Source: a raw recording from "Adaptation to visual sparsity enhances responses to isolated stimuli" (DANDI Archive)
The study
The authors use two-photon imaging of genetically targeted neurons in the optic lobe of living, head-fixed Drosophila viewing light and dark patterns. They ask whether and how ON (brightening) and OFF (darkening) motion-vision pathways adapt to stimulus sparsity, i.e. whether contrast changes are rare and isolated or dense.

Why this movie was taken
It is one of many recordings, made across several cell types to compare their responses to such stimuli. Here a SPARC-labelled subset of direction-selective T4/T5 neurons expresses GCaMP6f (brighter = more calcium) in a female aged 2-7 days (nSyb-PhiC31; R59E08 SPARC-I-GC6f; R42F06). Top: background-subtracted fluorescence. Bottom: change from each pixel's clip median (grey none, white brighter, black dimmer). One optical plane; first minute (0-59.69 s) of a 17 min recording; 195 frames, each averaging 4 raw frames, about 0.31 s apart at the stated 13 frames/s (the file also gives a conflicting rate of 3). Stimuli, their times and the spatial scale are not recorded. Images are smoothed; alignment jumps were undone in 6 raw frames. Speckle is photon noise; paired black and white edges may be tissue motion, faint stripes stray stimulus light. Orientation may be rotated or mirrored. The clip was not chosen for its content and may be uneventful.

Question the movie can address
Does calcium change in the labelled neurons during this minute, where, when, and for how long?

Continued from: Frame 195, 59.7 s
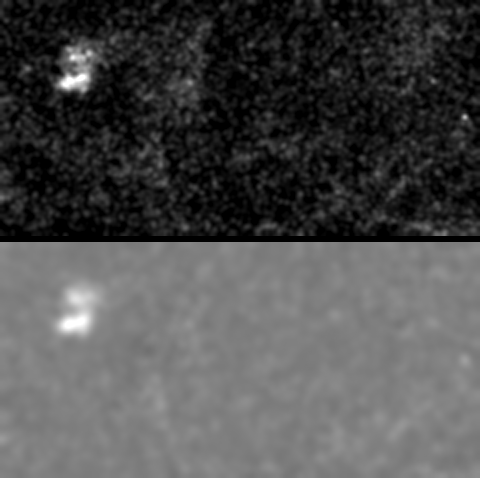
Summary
T4 and T5 neurons compute the direction of brightening and darkening motion, respectively. From other work, preferred-direction motion depolarizes them and calcium enters, which GCaMP6f reports as brightening. SPARC labels only some of the cells, so individual neurites can be followed.

Here the labelled neurites spent most of the minute near resting calcium and rose in brief, local episodes. The L-shaped neurite running into the broader patch, the compact patch, a marginal neurite and a far-side terminal were raised in turn at about 9-15 s. Other neurites followed at 23.7-27 s, during clear but mainly sideways tissue movement. A strand bordering the broader patch rose weakly at 30-32 s, then the far terminal, the L-shaped neurite and a lobed arbor at 32.6-37 s. A small far-side rise at 45.8 s preceded a strong one that passed from the broader patch to the compact one at 47-51 s. At 57.5 s the L-shaped neurite rose again, and the compact patch was still high when the clip ended. After their peaks most signals halved every 0.3-0.55 s, close to the 0.43 s reported for GCaMP6f in fly larval motor terminals (PMC4846379), so these are ordinary calcium transients. Different cells were driven at different times, more likely by stimuli than spontaneously.

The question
Partly answered. Calcium changes, in separate neurites, in episodes beginning near 9, 23, 32, 46 and 57 s; the four complete ones lasted about 3-6.5 s, with individual rises of about 0.5-4 s. The best evidence is signal over neurites visible at rest throughout the minute: the compact patch, the broader patch, the far terminal, the oblique neurite, and the thin neurite that rose near 25 s. The frames at 24.3-25.2 s include a real shift, yet after allowing for it the thin neurite matches its resting outline. Alignment failed at 12.0 s, and the last response has no visible end. Which stimulus drove each cell, direction preference and adaptation cannot be judged.

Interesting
1. The far terminal was activated from its inner part toward the field edge at 13.2-14.8 s and in the opposite order at 32.6-34.5 s, with almost no tissue movement. Stimuli sweeping in opposite directions across neighbouring receptive fields would explain this, with cells of different preferred direction, or weakly tuned ones, sharing the region. Confidence is moderate for the order, low for the cause. Mapping each cell's receptive field and varying stimulus direction and speed would test it.

2. The L-shaped neurite responded at 9.2, 33.5 and 57.5 s, about 24 s apart. In another fly recorded in the same way, activity in the first minute clustered at nearly the same times (about 11-16, 23-27, 33-38 and 45-54 s), and the two time courses correlated best with almost no offset (r about 0.56). A shared stimulus schedule is the simplest explanation. Confidence is moderate: it is one comparison, and that fly was also active at other times. Stimulus times would settle it.

3. The L-shaped neurite or broader patch rose before the compact patch at 9.2, 47.4 and 57.5 s, but with lags of about 0.3, 0.6 and 1.2 s, and the 34 s response had no such sequel. A variable lag fits separate cells crossed by different stimuli better than a fixed connection. Confidence is low. Lags that scale with stimulus speed would support it.

